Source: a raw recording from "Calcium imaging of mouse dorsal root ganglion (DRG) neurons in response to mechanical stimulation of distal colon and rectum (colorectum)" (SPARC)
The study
The authors image whole DRGs ex vivo, still connected to the distal colon and rectum (colorectum), to characterize how colorectal sensory neurons respond to mechanical and chemical stimuli and where they lie in thoracolumbar and lumbosacral ganglia.

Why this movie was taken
It is one of many recordings across mice, ganglia and stimuli, not chosen for what it shows. It films the L1 DRG of a male mouse, 23 weeks, zymosan group. VGLUT2 sensory neurons express GCaMP6f (brighter when calcium rises); only a small share of them serve the colon. The stimulus, read from the file name, is probably graded colorectal distension (15 to 60 mmHg); onset times are not recorded. "Lyr2" may mean a second focal layer (unsure). Top: widefield fluorescence, reduced in size. Bottom: same field, aligned, each spot's rise over baseline relative to its surroundings (black none, white 4%), lightly smoothed. It hides field-wide changes; focus shifts, movement or debris can light it up, and rings or crescents are probably dust on the optics. 175 frames, 0 to about 35 s (timed from this mouse's other recordings); one frame in 12 kept, so brief events can be missed. Scale unknown.

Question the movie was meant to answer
Do any neurons in this ganglion change their calcium signal during the recording, and if so, where and when?

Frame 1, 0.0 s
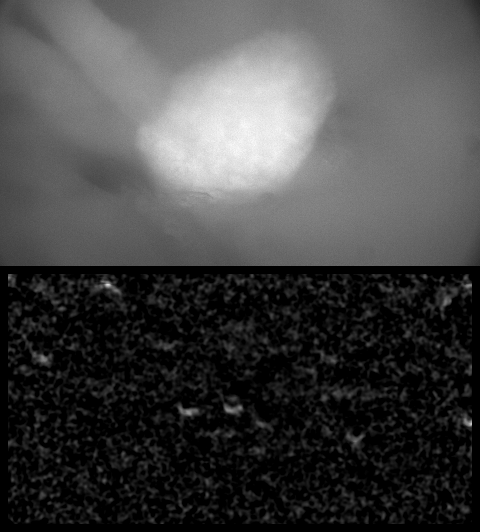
The L1 ganglion houses the cell bodies of sensory neurons. Each has a peripheral axon, which for a small share reaches the colorectum through the lumbar splanchnic pathway, and a central axon that enters the spinal cord. It appears here as a bright oval, with paler bundles that are probably its spinal nerve and roots leaving one end. Stretching the gut wall opens mechanosensitive channels in the endings, and the spikes travel toward the cord. When spikes also invade the soma, voltage-gated calcium channels open and GCaMP6f brightens within a fraction of a second, then fades as calcium is cleared. Graded distension, if that is the stimulus, should recruit low-threshold neurons first and high-threshold ones at higher pressures. In other work, intracolonic zymosan sensitizes these afferents; one animal cannot test that here.

At this moment no neuron is convincingly active. The ganglion's glow is pooled resting GCaMP6f fluorescence from many VGLUT2 neurons, blurred by out-of-focus light so that single somata barely separate. Two small crescents in the rise map lie over the ganglion, but similar marks lie beyond its edge, where there are no cell bodies, so dust combined with slight tissue movement explains them better than calcium. A responding neuron should instead appear as a compact, soma-sized spot that stays with the tissue and rises and decays.

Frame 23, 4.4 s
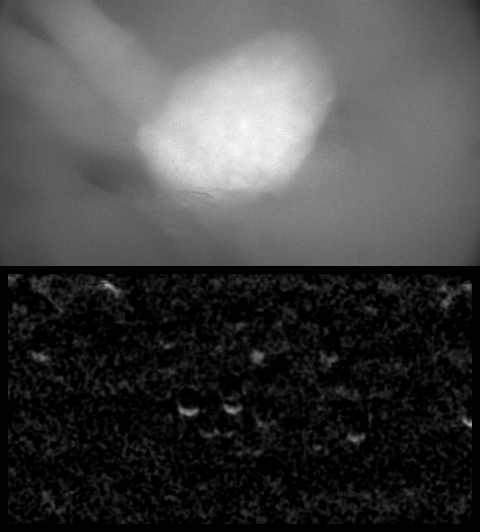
Two neurons have probably begun to respond by 4.4 s. The first lies deeper in the ganglion, where a soma that is already bright at rest gains a little over 1% between about 1.2 and 2.4 s and then slowly starts to fade. It sits close to a dust crescent, but the ganglion is still over this time and other bright points in it do not follow, so calcium explains the rise better than focus.

The second lies near the middle of the ganglion, toward the end away from the nerve bundles. A compact, roughly soma-sized spot climbs there from about 3.8 s and has gained roughly 2% by 4.4 s. A rise within about 0.7 s fits a short burst of spikes invading the soma and opening voltage-gated calcium channels. Out-of-focus glow from neighbouring cells dilutes both signals, so the calcium changes inside the cells could be larger. The newer rise must persist or decay smoothly to count. Even then, the frames cannot tell colonic drive from spontaneous firing.

The crescents stay fixed in place and shape, inside and outside the ganglion, which strengthens the dust reading. Most neurons show no detectable response.

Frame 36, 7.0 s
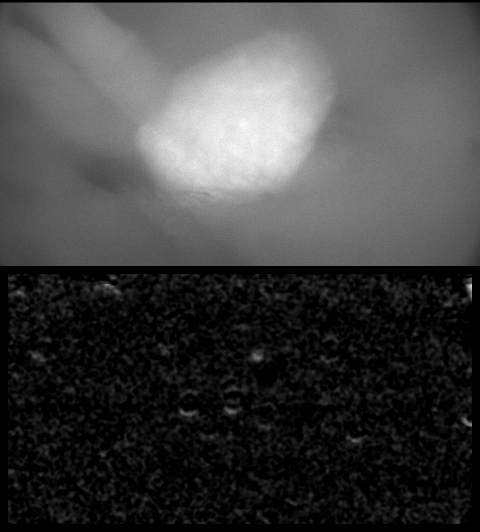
The neuron in the mid-ganglion now has a transient that fits a real calcium response: its signal peaks near 3% around 4.8 s, falls to about 60% of that by 6.2 s and then holds there through 7.0 s. The fast rise fits calcium entry during a burst of spikes. The slower fall probably combines calcium removal by pumps and mitochondria with GCaMP6f's own unbinding. In a similar colorectum and ganglion preparation, GCaMP6f returned to baseline within 1 to 2 s of a spike (PMC6513768), so a signal that stops falling while still this high favours continued low-rate firing over slow clearance alone.

The deeper neuron beside the bright resting speck fades to near its starting level by about 5.6 s, a slower and weaker response than its neighbour's.

The ganglion begins to shift at about 6.5 s and is still displaced at 7.0 s: the dust crescents weaken and gain faint partner arcs, while the mid-ganglion spot stays compact and in place. Its peak came before this shift, so movement did not cause the response, although it could slightly alter the late tail. No further neuron convincingly joins, so this is sparse activity, either colonic drive or spontaneous firing.

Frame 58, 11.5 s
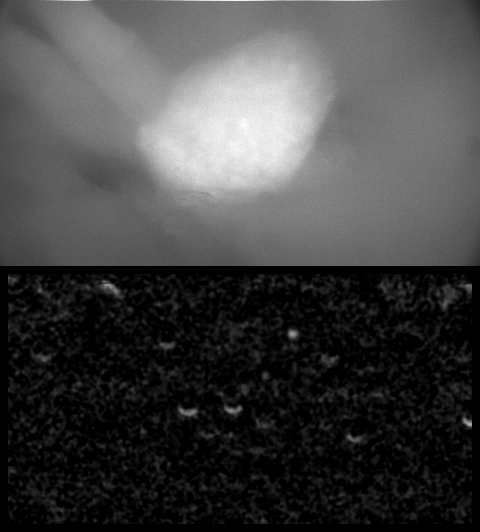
A second clear responder has joined, and the mid-ganglion neuron has fired again before falling quiet. The mid-ganglion neuron rebounds to a peak slightly above its first at 7.8 s, then fades until it is barely detectable by 10.7 s. Slow calcium clearance alone cannot produce a second rise, so renewed spiking probably reloaded the soma with calcium.

As that signal falls, another soma, nearer the end away from the nerve bundles, brightens from about 8.7 s, is strongest near 10.9 s and is still raised at 11.5 s. The deeper neuron by the bright speck is also raised again from about 7.4 s to 11 s. A faint spot between these cells has been building since about 10.7 s and may be a further neuron.

The ganglion stays displaced from about 6.6 to 11.2 s and is back where it started by 11.5 s. A shift held for nearly 5 s and then released could be a distension step pulling on the attached nerve, since a similar preparation used 5 s pressure steps (PMC6513768), but that is an inference. The mid-ganglion rebound comes about 1 s after the shift begins, which would fit distension drive; its first peak preceded any visible movement, which favours spontaneous firing. Staggered onsets would fit different thresholds or independent discharge.

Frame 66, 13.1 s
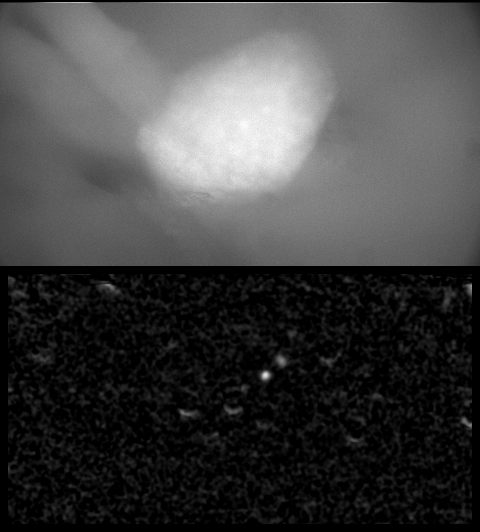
Activity is spreading: two more neurons load with calcium as the earlier responder, nearest the end away from the nerve bundles, fades to about a third of its peak. The spot that began faintly near 10.7 s is now a convincing soma: it brightens steadily to about 3.4% by 12.9 to 13.1 s, when it also shows in the raw image. A climb over about 2 s suggests sustained firing, each spike adding calcium faster than the cell clears it. A neighbour between these two climbs mostly between 11.9 and 12.5 s and is still edging up; its broader, softer spot fits a cell slightly out of focus.

The ganglion rests at its starting position from 11.5 to 12.9 s, so movement does not explain either climb. If the earlier held shift was a distension step, the first of these neurons began loading near its end and the second loaded after its release, so neither is simply following the onset of a stretch. A delayed or outlasting response, or independent spontaneous bursts, would fit better. The ganglion starts to shift again at 13.1 s.

A diffuse patch on the other side of the fading neuron lasts only from about 12.1 to 12.5 s, perhaps a deeper neuron firing briefly. The close spacing of the new pair does not by itself show coupling between the cells.

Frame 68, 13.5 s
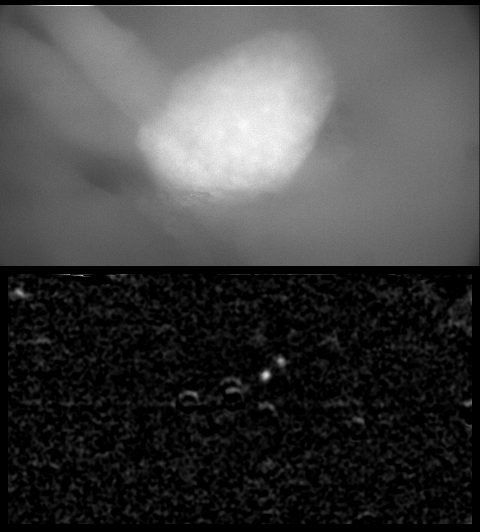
The two recently recruited neurons keep their calcium raised, but their rise has levelled off. The brighter soma holds at 13.3 s and is perhaps slightly dimmer by 13.5 s, while its softer neighbour, still climbing in my last note, stays about the same. A plateau suggests that calcium entry from continuing spikes roughly balances clearance. Over only 0.4 s, though, slow clearance and GCaMP6f's own decay could hold the signal up even if firing had just stopped.

The interval is also a useful movement test. The preparation shifts, and the dust crescents swap their bright edge to the opposite side, yet both neurons stay compact and fixed relative to the ganglion, which strengthens the calcium reading. The shift could come from gut contraction or distension tugging the attached nerve, but that is a guess. A faint curved mark deeper in the ganglion appears along with it, so I do not count it as a new responder. No further neuron convincingly joins.

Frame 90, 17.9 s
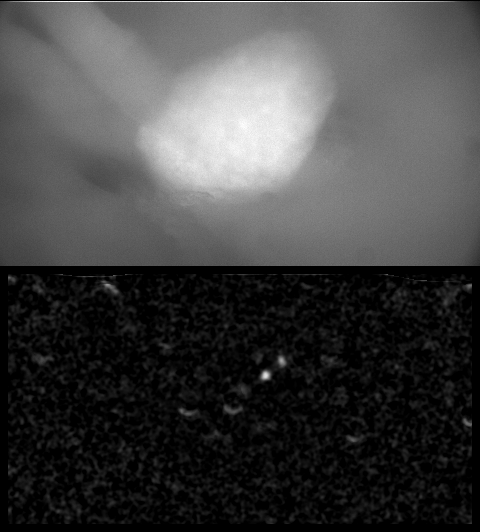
The mid-ganglion neuron that peaked at 4.8 and 7.8 s fires a third burst. Its soma brightens again from about 14.7 s, peaks near 16.6 s at roughly three quarters of its earlier height and has lost more than half of that by 17.9 s. The spot has the same centre and size as before, so this is the same cell rather than a new recruit. Its slower rise suggests a weaker or more drawn-out train of spikes.

Beside it, the two neurons recruited near 13 s are probably still firing: their calcium stays raised through 17.9 s. GCaMP6f in a similar preparation returned to baseline within 1 to 2 s of a spike (PMC6513768), so more than 4 s without steady decay points to spikes that keep replacing cleared calcium. Slowly adapting afferents or tonic spontaneous firing would look the same.

The ganglion is held in a second displacement, larger than the first, from about 13.3 to 17.7 s, and then returns. The third burst begins and ends its rise while that position is steady, so movement does not cause it. It also falls within a held shift, as the second burst did, which would fit a distension step driving this neuron, although its first burst did not. The deeper neuron by the bright speck may be brightening again from about 17.3 s.

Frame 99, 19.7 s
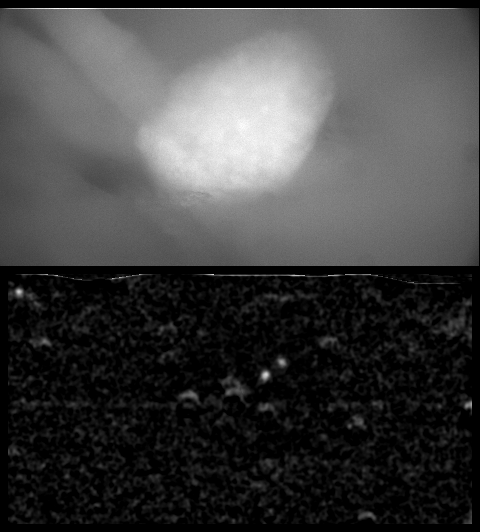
The two sustained neurons keep their calcium raised through 19.7 s, more than 6 s after recruitment, so both are probably still firing enough to offset clearance. The softer one dims slightly between about 18.1 and 18.9 s and looks clearer again by 19.7 s. It dims while the ganglion is back at its resting position and brightens as the ganglion shifts, so focus on a soma slightly out of the plane is as good an explanation as a change in firing.

The mid-ganglion neuron decays from its third burst and is close to baseline by 19.7 s, which fits calcium being cleared after its spikes stopped. The deeper neuron by the bright speck is raised again by more than 1%. At 18.1 to 19.3 s the ganglion lies where it did at 0 s, when that soma was dimmer, so the difference is probably calcium and not position.

At 19.5 to 19.7 s the ganglion shifts abruptly for a third time, about 6.5 s after the second shift began, and the dust crescents reverse. A patch beside the bright speck and a spot well outside the ganglion appear with that shift, so movement explains them better than calcium. The regular spacing makes a timed distension step a better explanation than chance movement.

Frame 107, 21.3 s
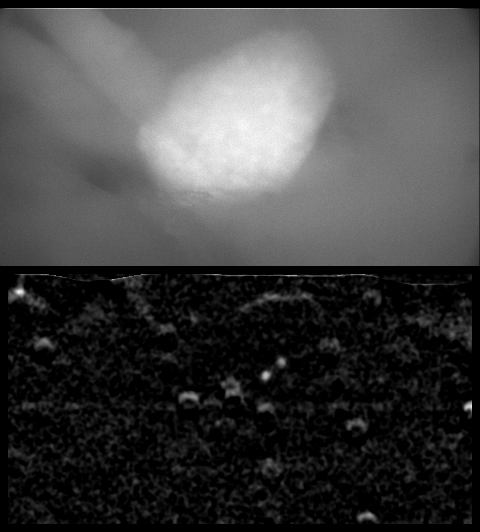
The same two neurons keep their calcium raised through 21.3 s, about 8 s after they were recruited, so both are probably still firing. The brighter soma dips by nearly a fifth around 20.7 s and has mostly recovered by 21.3 s, while its softer neighbour stays level. A brief fall in spike rate or a small focus change would each fit; there is no steady adaptation yet. The deeper neuron by the bright speck fades over the same interval, and the mid-ganglion neuron is quiet.

The shift that began at 19.5 s is held, and it is larger than the two before it. The dust crescents strengthen in the same orientation, and an arc builds along the ganglion's outer margin, where the tissue has moved. Three abrupt shifts at regular intervals, each larger than the last, fit graded distension of the gut tugging the attached nerve; slow drift would not do this. If so, the pair's calcium is not visibly boosted by a stronger stretch, which argues against a simple pressure response in these two cells. The mid-ganglion patch beside the bright speck persists with the other movement marks and shows no rise and decay of its own, so I do not count it as a neuron.

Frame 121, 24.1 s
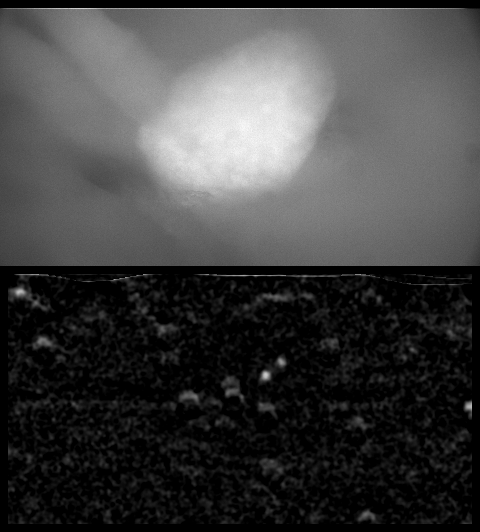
The mid-ganglion neuron fires again while the pair stays active. Its soma brightens from about 21.7 s, peaks near 22.5 s at roughly 1.5% and has largely faded by 23.3 s. The spot sits where its earlier bursts did, and the ganglion is held still through the whole rise and fall, so this is calcium. Each of the three held shifts has now contained one peak from this neuron, which would fit distension drive. Against that, it also fired before any shift, and its peaks shrink from burst to burst as the shifts grow, the opposite of an afferent that encodes pressure. Spontaneous bursting, or an ending that fatigues, remains possible.

The two sustained neurons still hold their calcium raised at 24.1 s, about 11 s after recruitment. The brighter soma runs slightly lower from about 21.7 to 23.3 s and is clear again by 24.1 s; small changes in spike rate or focus would explain the wavering better than steady adaptation.

By 24.1 s the ganglion is starting to move back: the dust crescents, the arc along the ganglion's margin and the mid-ganglion patch weaken together while both neurons stay compact and bright, which again separates calcium from movement.

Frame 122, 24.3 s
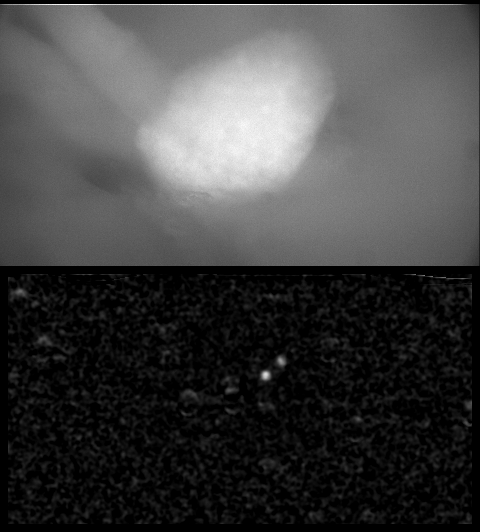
The two sustained neurons keep their calcium raised through 24.3 s with no clear change, so both are probably still firing. An interval of 0.2 s is too short to tell ongoing spikes from slow clearance; that reading rests on the 11 s plateau.

What changes is the preparation, which abruptly continues the return that began by 24.1 s. The dust crescents inside and outside the ganglion fade to faint paired arcs, and the marginal arc and mid-ganglion patch almost vanish. Both somata remain compact and bright through this, which is strong evidence that their signal is calcium.

The shift has been held for nearly 5 s, about as long as the two before it, which fits the end of a distension step rather than drift. If gut tension is easing, that has not yet quieted these neurons, although any fall in calcium would lag behind a drop in firing. No other neuron is convincingly active.

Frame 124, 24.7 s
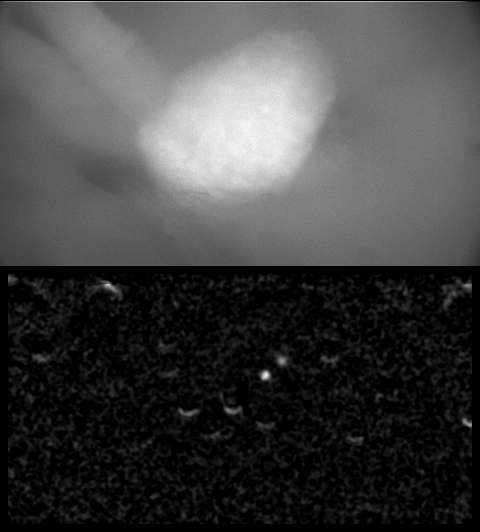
Both sustained neurons keep their calcium raised through 24.7 s, so both are probably still firing. The brighter soma edges up to about its highest level, and its softer neighbour spreads slightly without losing total signal, as a soma just out of the focal plane would when the tissue moves. Neither shows the fall expected if its firing had stopped.

The ganglion keeps moving back toward the position it held at the start and between the earlier shifts, quickly at first and then more slowly: the dust marks inside and outside it brighten along a single edge again by 24.5 s. A fast return with a slower tail would fit a stretched gut and nerve relaxing when pressure is released, though the frames do not show the gut itself. The new arcs, including one over the nerve bundles, where few or no cell bodies are expected, appear with the movement, so no new neuron is convincingly recruited. If distension has just ended, this pair is not switched off by it.

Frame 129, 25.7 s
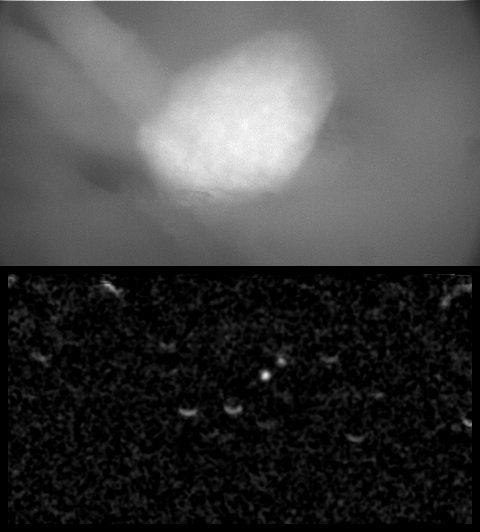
Both sustained neurons keep their calcium raised through 25.7 s, more than 12 s after recruitment, so both are probably still firing. The softer neighbour looks slightly weaker and more irregular around 25.3 to 25.5 s, but by 25.7 s it is compact again, with no steady fall. It looked much the same when the ganglion last lay in this position, near 18 to 19 s, so focus may account for the difference.

The quick movement has ended, with the ganglion back at its starting position: the dust crescents have the orientation and strength they had at 0 s. This allows a fair comparison, and the brighter neuron is about as bright here as it was at the same position near 18 to 19 s, at roughly 3.5%. Its firing has therefore not declined measurably in the past 6 s. If the held shifts are distension steps, the pair stays active in the gaps between them as well as during them. No other neuron is convincingly active.

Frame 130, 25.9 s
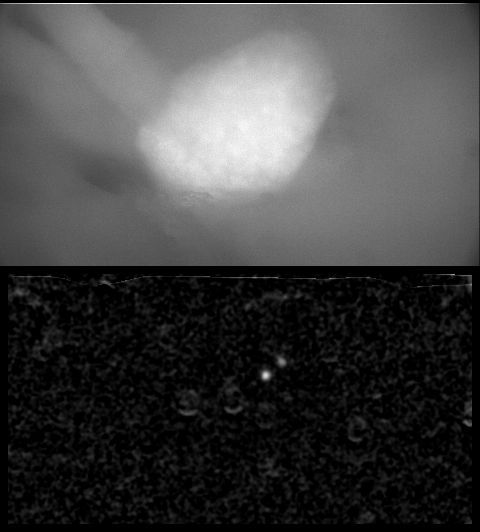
The two sustained neurons keep their calcium raised through 25.9 s with no clear change. Both are probably still firing, though 0.2 s alone is too short to separate ongoing spikes from slow clearance. The softer neighbour stays compact and about as bright overall as at 25.7 s.

The ganglion's rest is brief, because it starts to move again: the dust crescents inside and outside it weaken into faint rings, and the mark over the nerve bundles fades, which supports reading that mark as movement rather than activity. This onset comes about 6.5 s after the third shift began, the same spacing as before, so it is probably the start of another step in the series. Neither neuron's signal follows the start of the movement, so it does not detectably alter their firing over this interval. No other neuron convincingly joins.

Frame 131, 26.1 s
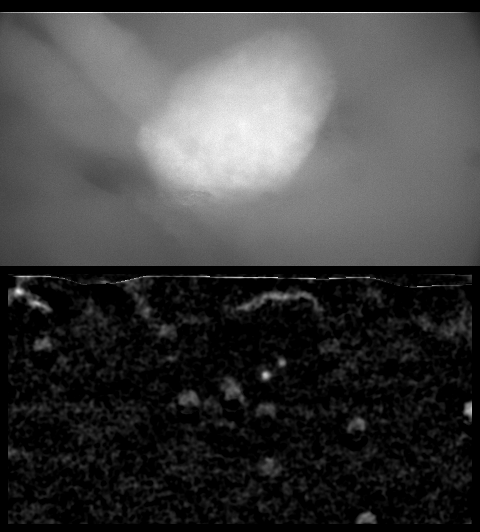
The preparation makes its largest jump so far, and the two sustained neurons look slightly dimmer without good evidence that they stopped firing. The ganglion moves abruptly between 25.9 and 26.1 s, so defocus or motion blur probably spreads each soma's light. Both neurons weaken together while staying compact and fixed in the tissue. A real calcium fall would probably take longer than 0.2 s, since the earlier responders faded over seconds, but reduced firing can be tested only once the tissue settles.

Several broad patches appear at once, inside the ganglion and well outside it, alongside streaks near the nerve bundles and an arc along the ganglion's margin. Dust left behind by the moving tissue and displaced edges explain these better than simultaneous recruitment of neurons.

This is the fourth shift, each larger than the last by a similar amount and about 6.5 s apart. A similar preparation used ascending 5 s steps of 15, 30, 45 and 60 mmHg (PMC6513768), so the movement is probably the distended gut pulling the attached nerve, and this would be the highest pressure. Even this step recruits no burst of calcium in new neurons at its onset.

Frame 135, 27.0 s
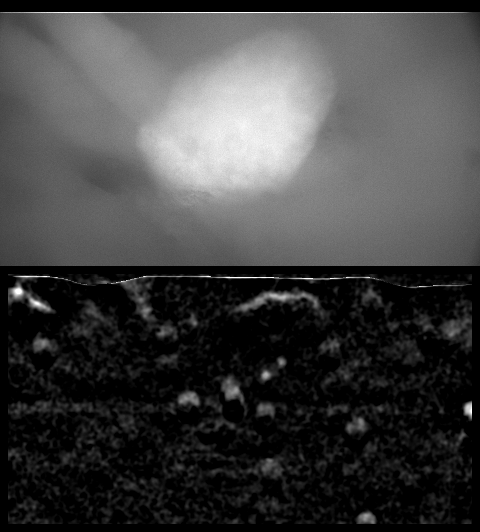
The two sustained neurons still show raised calcium at 27.0 s, nearly 14 s after recruitment, so both are probably still firing, but the brighter one may be starting to slow. Its spot holds until about 26.6 s, then looks slightly dimmer and less round, while its softer neighbour stays about the same. Slowing spikes that let clearance gain on calcium entry would fit. However, the ganglion has not returned to its earlier position, so altered focus could also reshape the signal, and the drop must continue to count.

The displacement persists through the 0.9 s after the jump, as it did after the three smaller shifts. That rules against a brief knock with immediate recoil and fits sustained pull on the attached nerve, probably from a held distension. The broad patches inside and outside the ganglion persist together, several sharpening into crescents with dark partners, as displaced dust and tissue edges would. The mid-ganglion patch behaves the same way, so no additional neuron is convincingly recruited.

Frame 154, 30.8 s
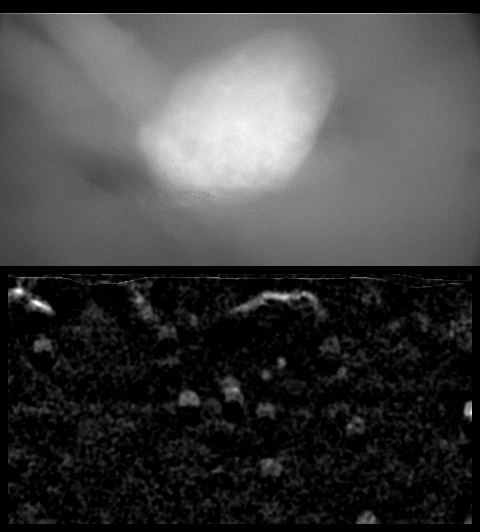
The brighter sustained neuron is now losing calcium, about 15 s after it was recruited, so its firing has probably slowed. Its soma falls gently through 28.2 s, is clearly dimmer by 29.0 s and falls further, until by 30.8 s it is no brighter than its neighbour. This supports the slowing I suspected at 27.0 s. A fall spread over 2 to 3 s resembles the decay of the earlier responders and fits clearance overtaking calcium entry.

Movement explains it poorly: the ganglion stays displaced, and the dust crescents and marginal arc change little while the soma fades, with only slight weakening of several marks at 30.8 s. The softer neighbour, next to it, loses much less and probably still fires, which also argues against a shared focus change.

The two neurons are therefore separating. Adaptation of one afferent or the end of a spontaneous burst would each fit; because the displacement is held throughout, there is no sign that the stimulus is falling. The mid-ganglion neuron shows a faint rise near 28.4 s, at most 1%, which could be another, still weaker burst. No new neuron convincingly joins.

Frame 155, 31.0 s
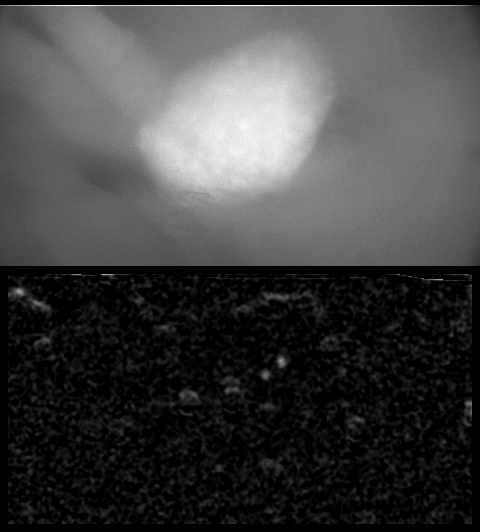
Both sustained neurons still have raised calcium at 31.0 s, nearly 18 s after recruitment, so neither has clearly stopped firing. The one farther from the nerve bundles brightens by about a quarter as the ganglion moves back and now stands out over its neighbour. New spikes could raise calcium within 0.2 s, but the timing makes recovered focus the better explanation.

The initially brighter neuron recovers much less. It stays near 2%, where it read more than 3% when the ganglion passed through similar positions near 13.5 and 24.3 s. Its fall by 30.8 s was therefore mostly a real loss of calcium, which fits slower firing, and the separation of the pair is real even though the displaced position exaggerated some dimming.

The marginal arc, the streaks near the nerve bundles and the broad patches inside and outside the ganglion weaken together, which supports reading them as movement. The displacement was held for nearly 5 s, so this is probably the release of the last and largest distension step. It has not yet quieted the pair, and the brighter neuron slowed during the step rather than at its end. No new neuron joins.

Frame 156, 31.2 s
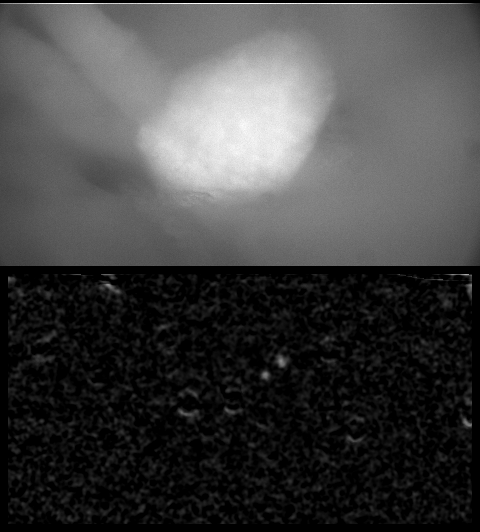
Both sustained neurons keep their calcium raised through 31.2 s, about 18 s after recruitment, with no clear change in either over 0.2 s. The soma farther from the nerve bundles remains the brighter of the two, and its neighbour stays near its reduced level. The interval is too short for clearance to show, and the ganglion is still moving, so small differences in shape do not count as changes in firing.

The preparation continues its return toward its starting position. The marginal arc and the broad patches inside and outside the ganglion disappear, and the dust marks shrink to thin crescents with their bright edge reversed. The loss of those patches supports the view that they were not recruited neurons. The pair outlasts both the large displacement and its release, so its signal is calcium. If gut tension has eased, as the movement suggests, their firing has not visibly followed yet. No new neuron joins.

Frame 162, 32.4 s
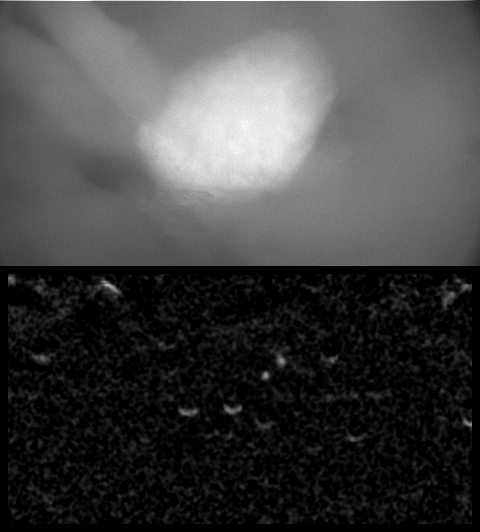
Both sustained neurons keep their calcium raised through 32.4 s, about 19 s after recruitment, so both are probably still firing enough to offset clearance. Neither keeps fading now that the ganglion is moving back. The two are no longer alike, however. By 32.4 s the ganglion again lies where it was at 25.7 s, and in that same position the soma nearer the nerve bundles has dropped from about 3.5% to near 2%, while its neighbour is almost unchanged. The decline seen by 30.8 s was therefore a real fall in calcium, and this neuron has settled at a lower level, as it would if it fired more slowly.

The ganglion creeps through the last part of its return, gradually this time rather than in a jump: the dust crescents thicken until they match those at the start, and faint marks build over the nerve bundles and at the ganglion's margin. These strengthen together, so I do not count the marginal one as a neuron. Relaxing gut and nerve after a distension would fit this creep. It neither silences the pair nor convincingly recruits another neuron.

